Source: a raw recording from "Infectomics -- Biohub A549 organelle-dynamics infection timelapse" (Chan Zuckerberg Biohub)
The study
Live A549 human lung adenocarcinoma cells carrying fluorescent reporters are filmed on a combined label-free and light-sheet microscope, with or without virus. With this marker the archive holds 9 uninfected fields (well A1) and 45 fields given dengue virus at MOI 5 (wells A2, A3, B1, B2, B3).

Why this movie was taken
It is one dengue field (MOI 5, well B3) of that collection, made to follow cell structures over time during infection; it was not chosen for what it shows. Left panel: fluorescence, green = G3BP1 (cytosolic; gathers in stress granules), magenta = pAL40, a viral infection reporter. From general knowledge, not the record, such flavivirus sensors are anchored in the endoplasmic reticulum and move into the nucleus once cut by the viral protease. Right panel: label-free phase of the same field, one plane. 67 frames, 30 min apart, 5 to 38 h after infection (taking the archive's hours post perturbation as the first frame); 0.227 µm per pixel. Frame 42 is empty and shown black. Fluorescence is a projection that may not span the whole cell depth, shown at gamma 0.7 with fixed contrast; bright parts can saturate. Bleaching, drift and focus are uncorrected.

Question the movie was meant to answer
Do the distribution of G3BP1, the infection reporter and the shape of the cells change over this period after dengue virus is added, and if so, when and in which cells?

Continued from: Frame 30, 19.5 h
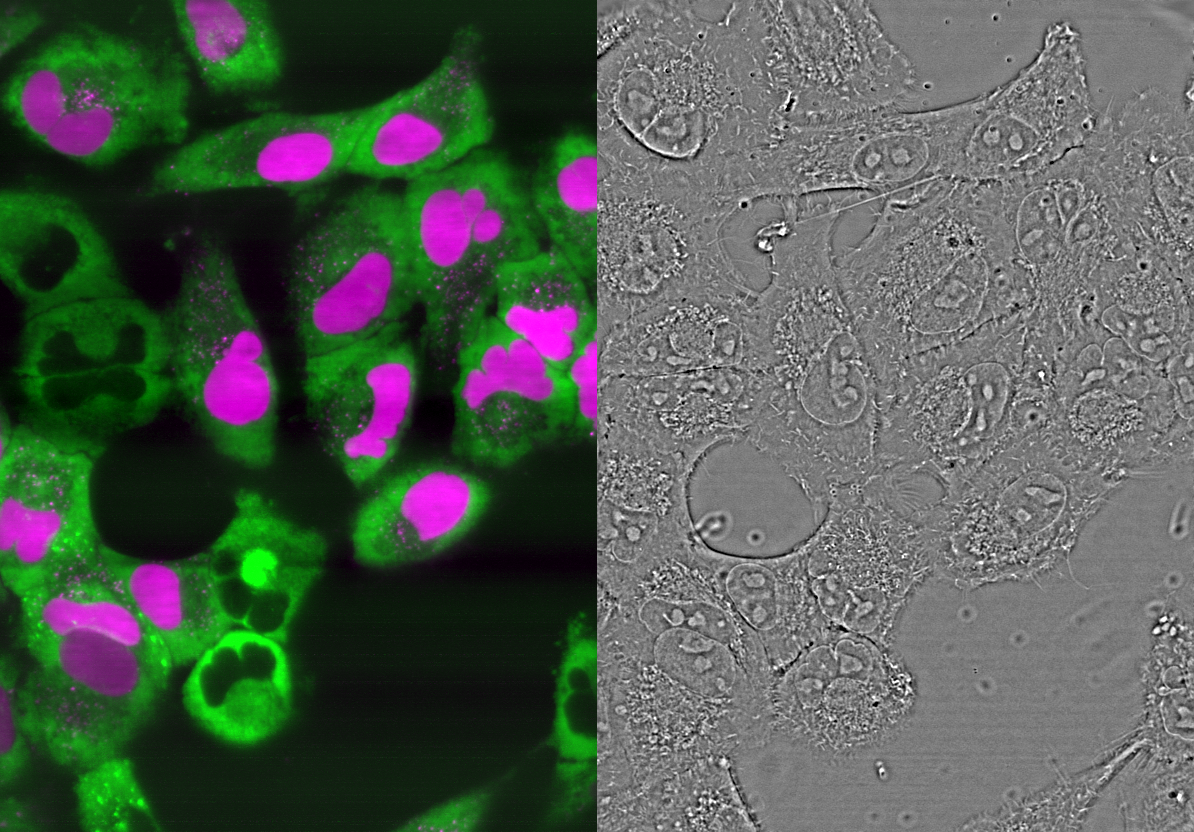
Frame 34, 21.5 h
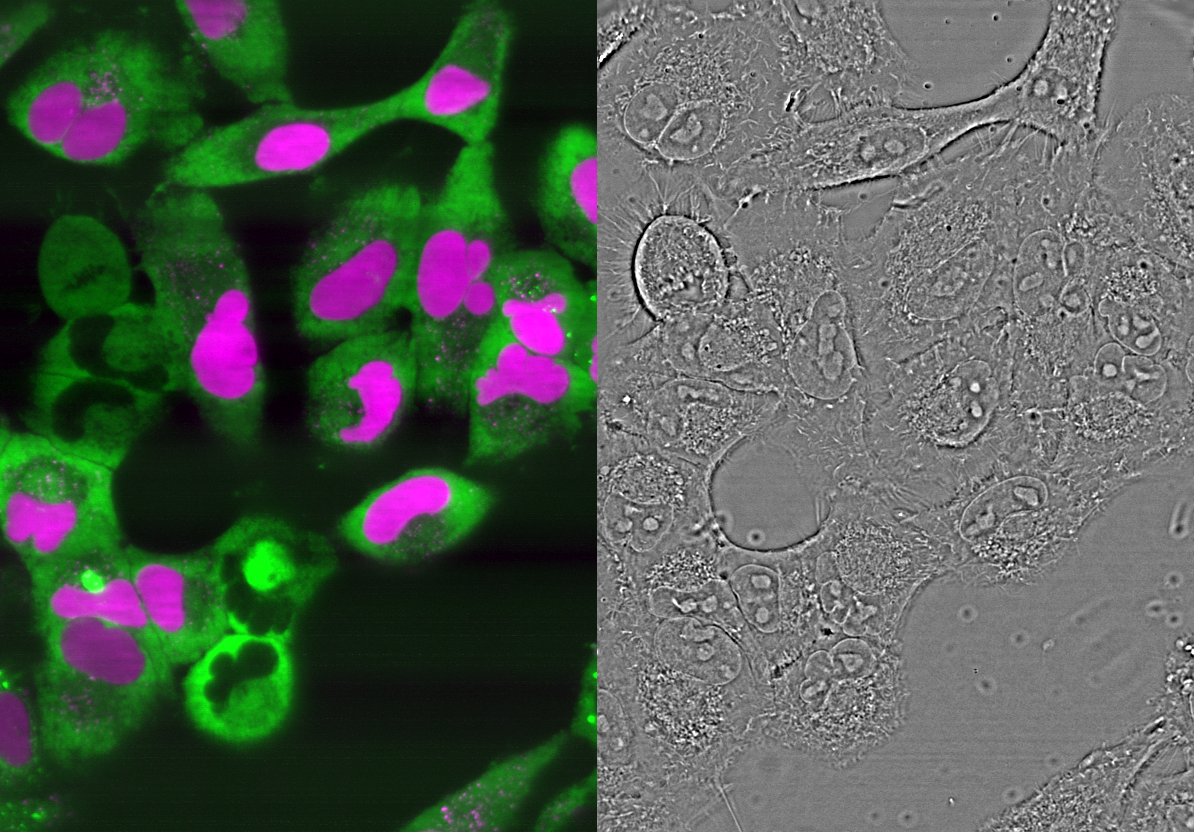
G3BP1 now condenses in a reporter-positive cell: in the lower cluster, the scattered G3BP1 puncta of 19.5 h give way to a perinuclear cluster by 20.5 h and one compact body in a nuclear cleft by 21.5 h. The cell stays spread, so gathering does not require mitosis at that moment. Transport toward the centrosome followed by fusion is a likely route, though dissolution and regrowth could look the same. The G3BP1-bright daughter's body has now lasted 4.5 h, again favouring a stable deposit over a transient stress granule. Because the bodies occur in both pAL40-positive and dark cells, visible reporter activation is not required; dark cells may still carry virus.

The upper cell of the pAL40-poor pair enters mitosis: its nucleus becomes rounder by 20.0 h, and by 21.5 h the cell is rounded on retraction fibres with a G3BP1-poor metaphase plate.

Nuclear pAL40 persists in positive cells but has stopped climbing in the ones that can be followed, as if most of the cleavable reporter there has been released or new supply balances loss; only the brightest nuclei approach the display limit. The puncta-bearing lower-edge cell retracts largely out of view, its fate unknown.

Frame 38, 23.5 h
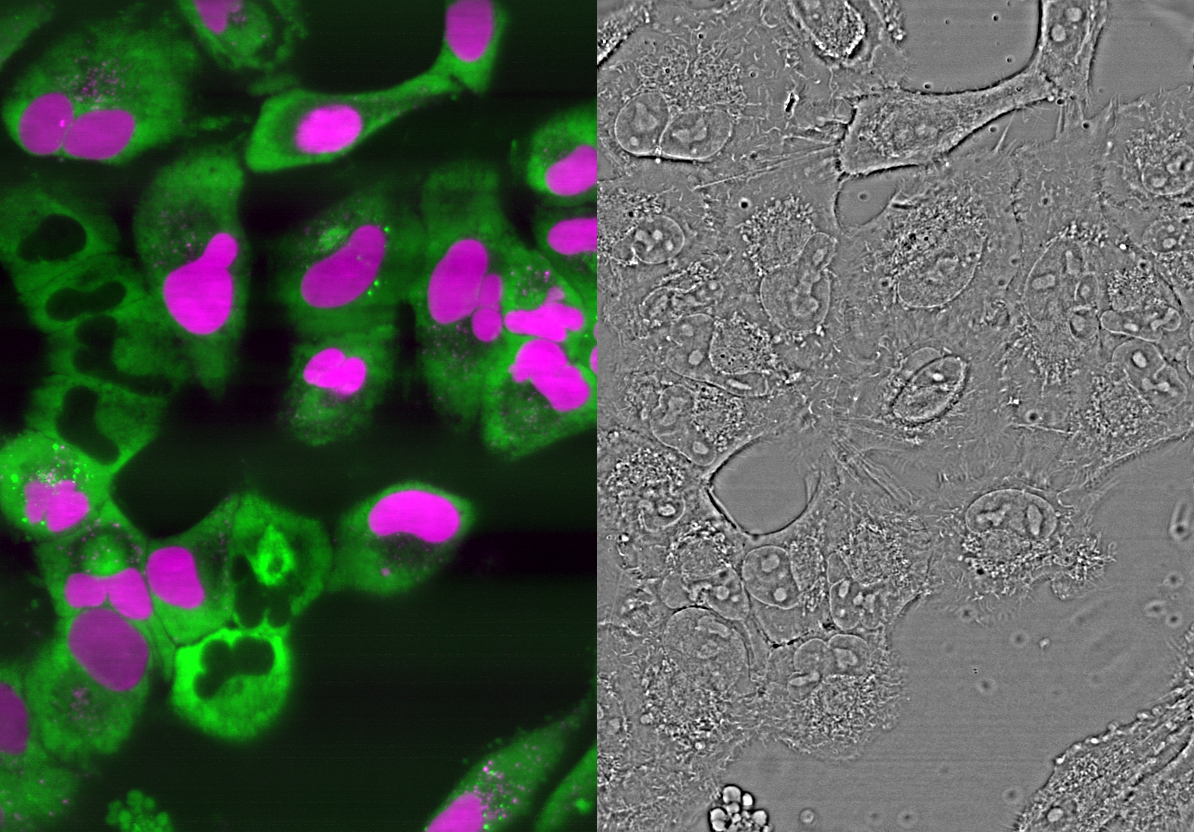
G3BP1 bodies now prove less stable than I suggested. Between 22.5 and 23.5 h the G3BP1-bright daughter's compact body opens into an irregular ring, and the lower-cluster body loosens into a diffuse patch. They are therefore probably remodelling condensates rather than inert deposits, though material trapped around organelles is possible. Another pAL40-positive cell, in the centre, gains peripheral G3BP1 puncta by 22.5 h; these dwindle as a fuzzy perinuclear patch appears, which suggests inward gathering or local reassembly.

Division continues. The metaphase cell of the pAL40-poor pair has two daughters by 22.0 h, so that lineage now numbers four dark-nucleus cells. A field-edge positive cell disperses pAL40 at 22.0 h, and its daughters' nuclei have refilled by 23.0 h.

Damage may be starting in a neighbour: the crescent-nucleus cell contracts, dims in G3BP1 and compacts its nucleus, possibly early death. Clustered blebs at the lower edge look apoptotic, but their source cell is uncertain.

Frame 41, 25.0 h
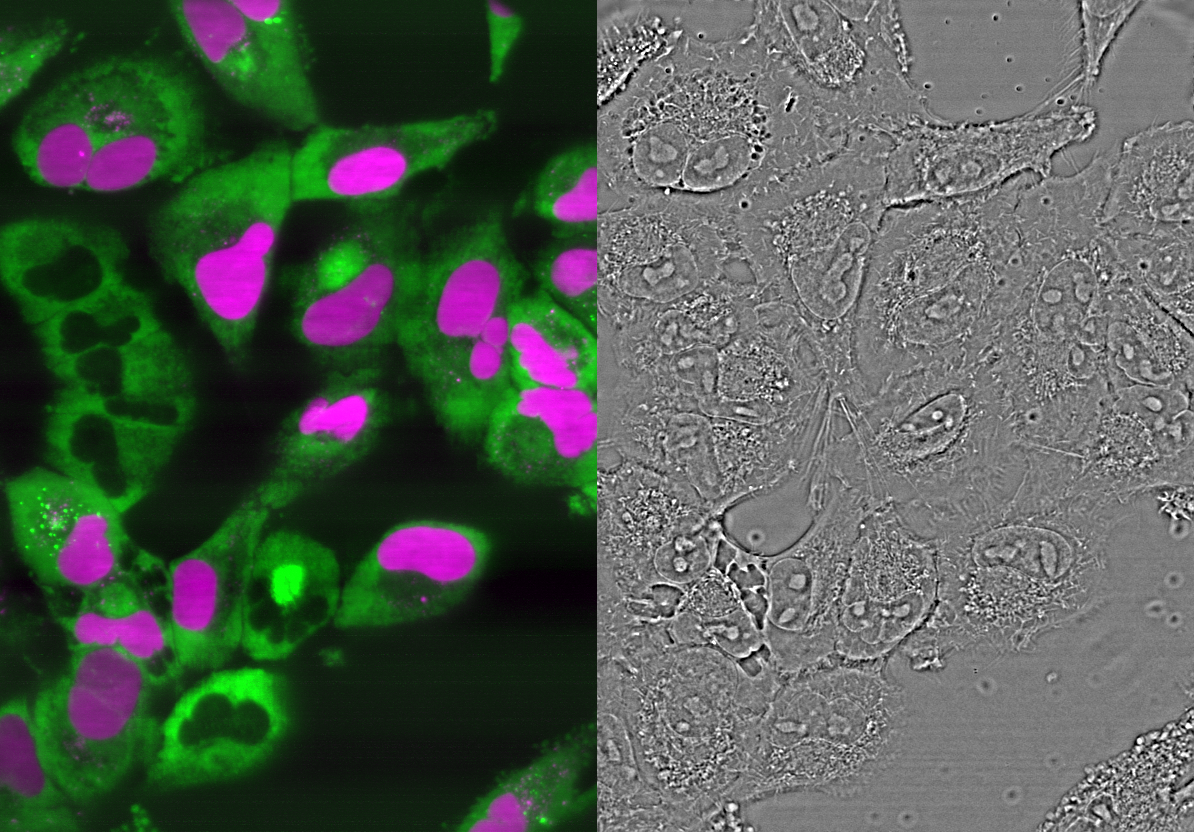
G3BP1 keeps rearranging inside live, attached cells. In the central pAL40-positive cell, the perinuclear patch grows and brightens through 25.0 h as the peripheral puncta largely disappear, which strengthens the case for inward gathering, though release and local reassembly remain possible. The pAL40-dark, G3BP1-bright daughter re-compacts its ring into one solid body, again fitting a remodelling condensate and showing that visible reporter activation is not required. A positive cell at the top of the lower cluster keeps its scattered puncta, which become more distinct.

Within that cluster, neighbours are partly losing contact: gaps open between them by 24.0 h and persist, crossed by thin G3BP1-containing strands. Contraction pulling weak junctions apart is probable; infection-driven damage cannot be assumed.

The contracted neighbour I flagged as possibly dying elongates instead, its tail approaching a protrusion from the lower cluster. It retains compact nuclear pAL40, so imminent death looks less likely.

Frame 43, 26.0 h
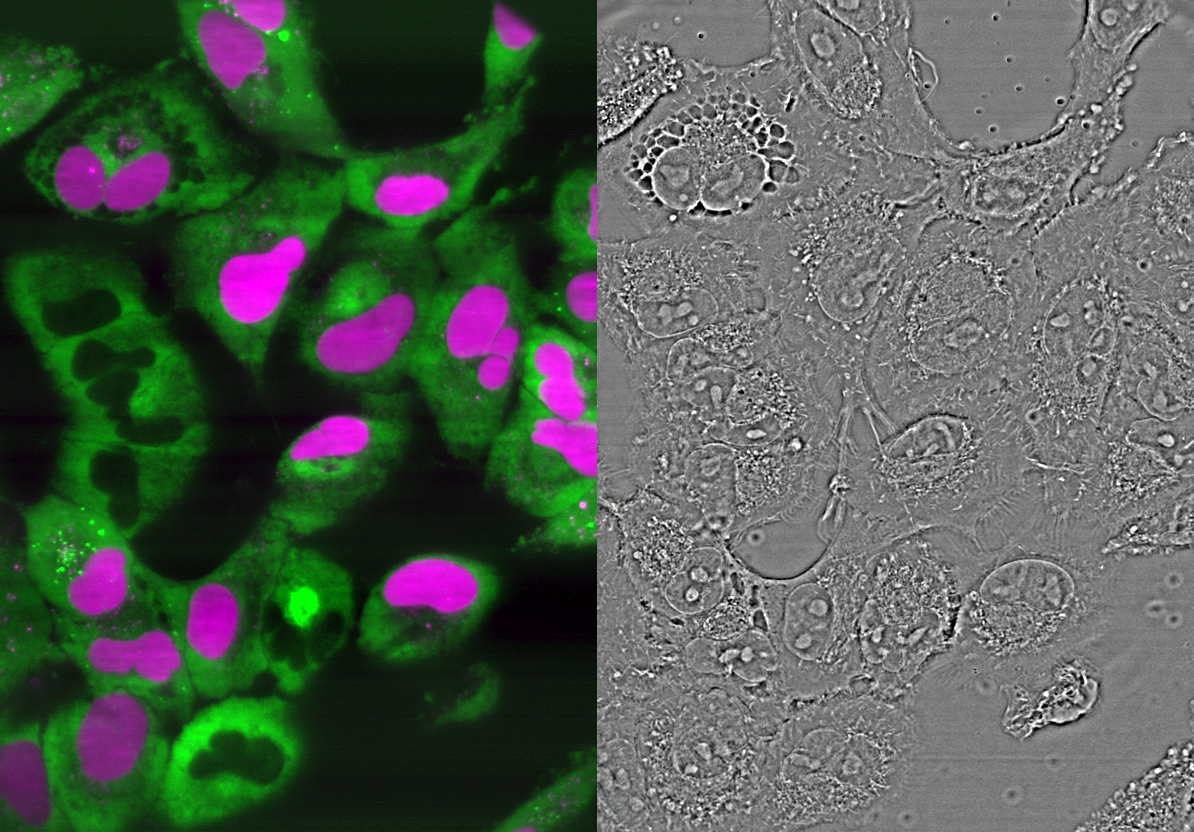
The upper-corner multinucleate cell is now under visible stress of a different kind: large vacuoles crowd around its nuclei, enlarged from much smaller ones at 25.0 h. They have sharp borders in phase and exclude G3BP1, so they are probably membrane-bound compartments swelling and perhaps fusing. Dilated ER and swollen endosomes or lysosomes are both possible. In other work, some flaviviruses cause ER-derived vacuolation, but one cell here cannot establish that cause. The cell is not clearly dying, because its nuclei stay smooth and keep pAL40, and its G3BP1 remains cytoplasmic.

Elsewhere, cells recover. The contracted neighbour respreads, its nucleus broadens and G3BP1 rings a perinuclear clearing, further against early death. Gaps in the lower cluster largely close, so contact loss was reversible. The central cell's G3BP1 patch becomes dimmer and more diffuse, probably dispersing, whereas the dark-nucleus daughter keeps its compact body.

A shrunken, ragged body without visible pAL40 appears in the open space, probably a dead-cell remnant of unknown origin.

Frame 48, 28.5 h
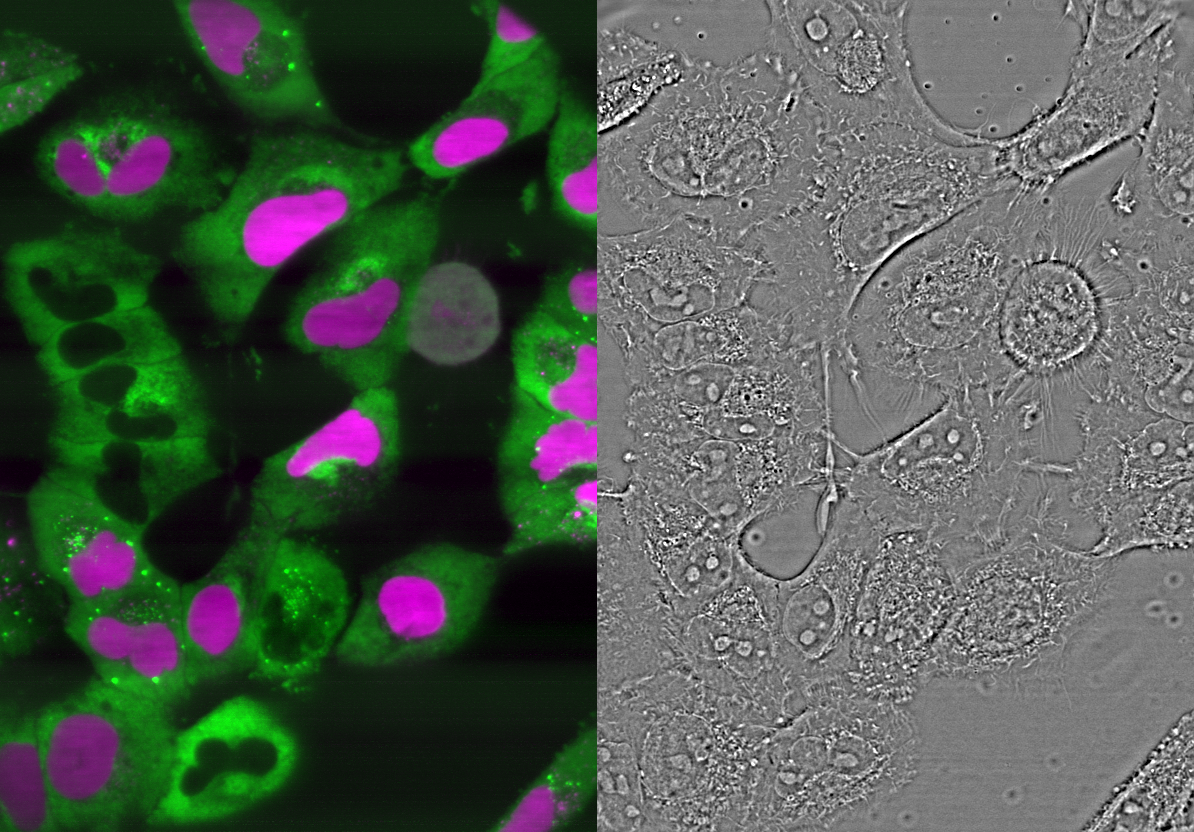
A pAL40-positive cell condenses G3BP1, clears most of it, and still enters mitosis. The cell with the lobed, fragmented nucleus has diffuse G3BP1 at 27.0 h, puncta throughout its cytoplasm at 27.5 h, and only a few at 28.0 h. Such rapid reversal fits stress granules, though their content is untested. At 28.5 h it is round on retraction fibres, with pAL40 and G3BP1 mixed throughout. Nuclear-envelope breakdown in mitosis is likelier than death, given the smooth outline; no division is visible yet. Protease activity evidently does not prevent G3BP1 condensation here.

The G3BP1-bright daughter's compact body breaks into scattered puncta between 26.5 and 27.0 h and stays dispersed, confirming a remodelling condensate.

The multinucleate cell recovers from vacuolation: most vacuoles shrink by 27.0 h and are gone by 28.0 h, so the swelling was reversible. G3BP1 then concentrates between its nuclei. The central cell's perinuclear G3BP1 patch persists, so my reading that it was dispersing was premature.

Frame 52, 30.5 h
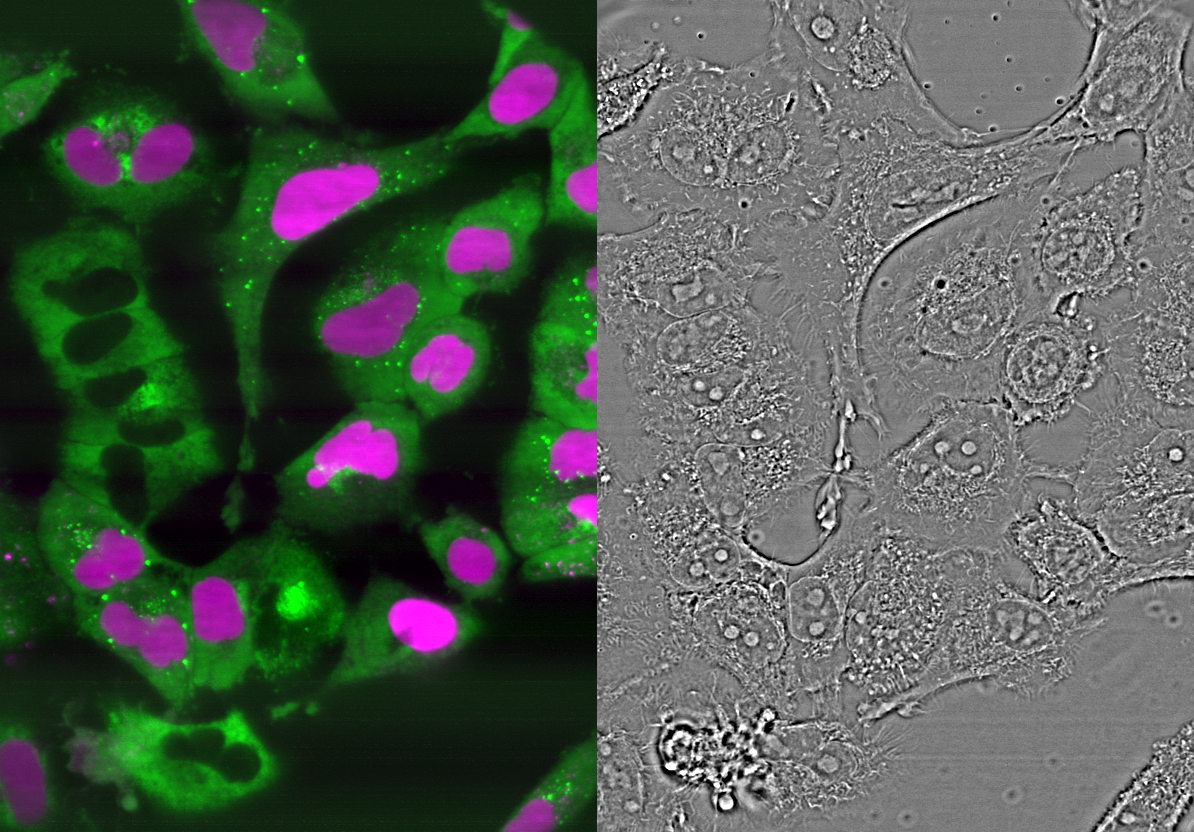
A pAL40-positive cell dies abruptly, the clearest death so far. Beside the horseshoe-nucleus cell, it is spread with an intact nucleus at 29.5 h; by 30.0 h it has collapsed into refractile blebs with a small pAL40-positive remnant, and its fluorescence fades by 30.5 h. This resembles apoptosis. Infection may be responsible, but other positive cells survive.

Two positive cells divide meanwhile. The rounded cell was indeed mitotic: it elongates at 29.5 h, and two daughters have refilled nuclei by 30.0 h. A neighbour of the lower cluster goes from interphase to a pAL40-enriched metaphase plate by 29.0 h and two daughters by 29.5 h, so some freed reporter associates with chromosomes.

G3BP1 redistributes both ways. The dark-nucleus daughter gathers its puncta into one body by 29.5 h, so condensation is cycling. The central cell's patch finally loosens, and scattered puncta appear there and in the large neighbour above at 30.5 h, possibly new stress granules.

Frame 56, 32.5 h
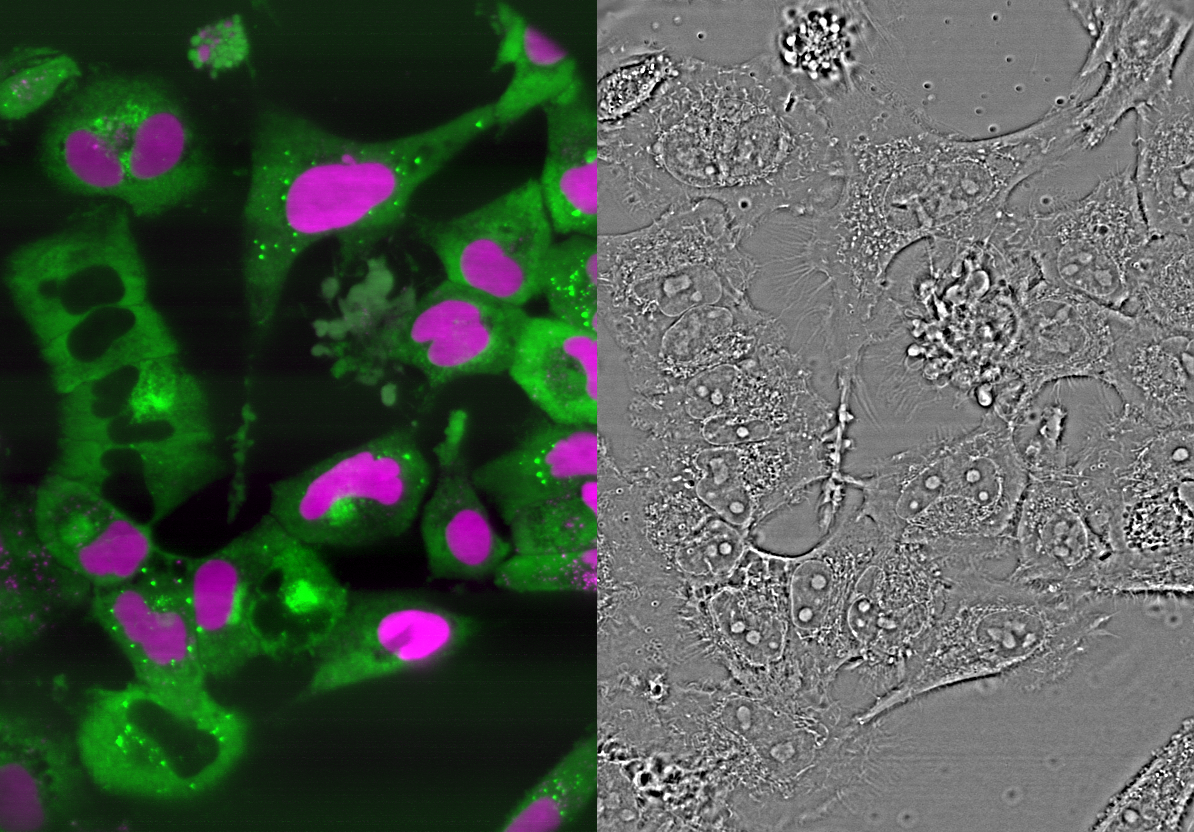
A second pAL40-positive cell dies, and this time G3BP1 condensation precedes it. The central cell, whose patch had loosened into puncta, draws in its margins by 31.0 h. By 31.5 h it has collapsed into blebs around a shrunken nucleus, and by 32.0 h most of its G3BP1 and pAL40 signal is gone, suggesting apoptosis-like collapse followed by membrane leakage. A positive cell at the upper edge, also carrying G3BP1 puncta, is spread at 31.5 h and gone from its place by 32.0 h, leaving only thin traces; the blebbed pAL40-containing body there at 32.5 h is probably that cell, so a third death.

Condensation need not mean imminent death: the large neighbour keeps its many small puncta through 31.5 h, then has fewer and apparently larger ones by 32.0 h, as fusing or coarsening stress granules would, while it stays attached. In the lower cluster, a positive cell's puncta give way to a perinuclear patch. The pAL40-dark horseshoe-nucleus cell, previously diffuse, also gains puncta by 31.5 h, so visible reporter activation is still not required. Infection, local stress and cell-specific damage all remain possible causes.

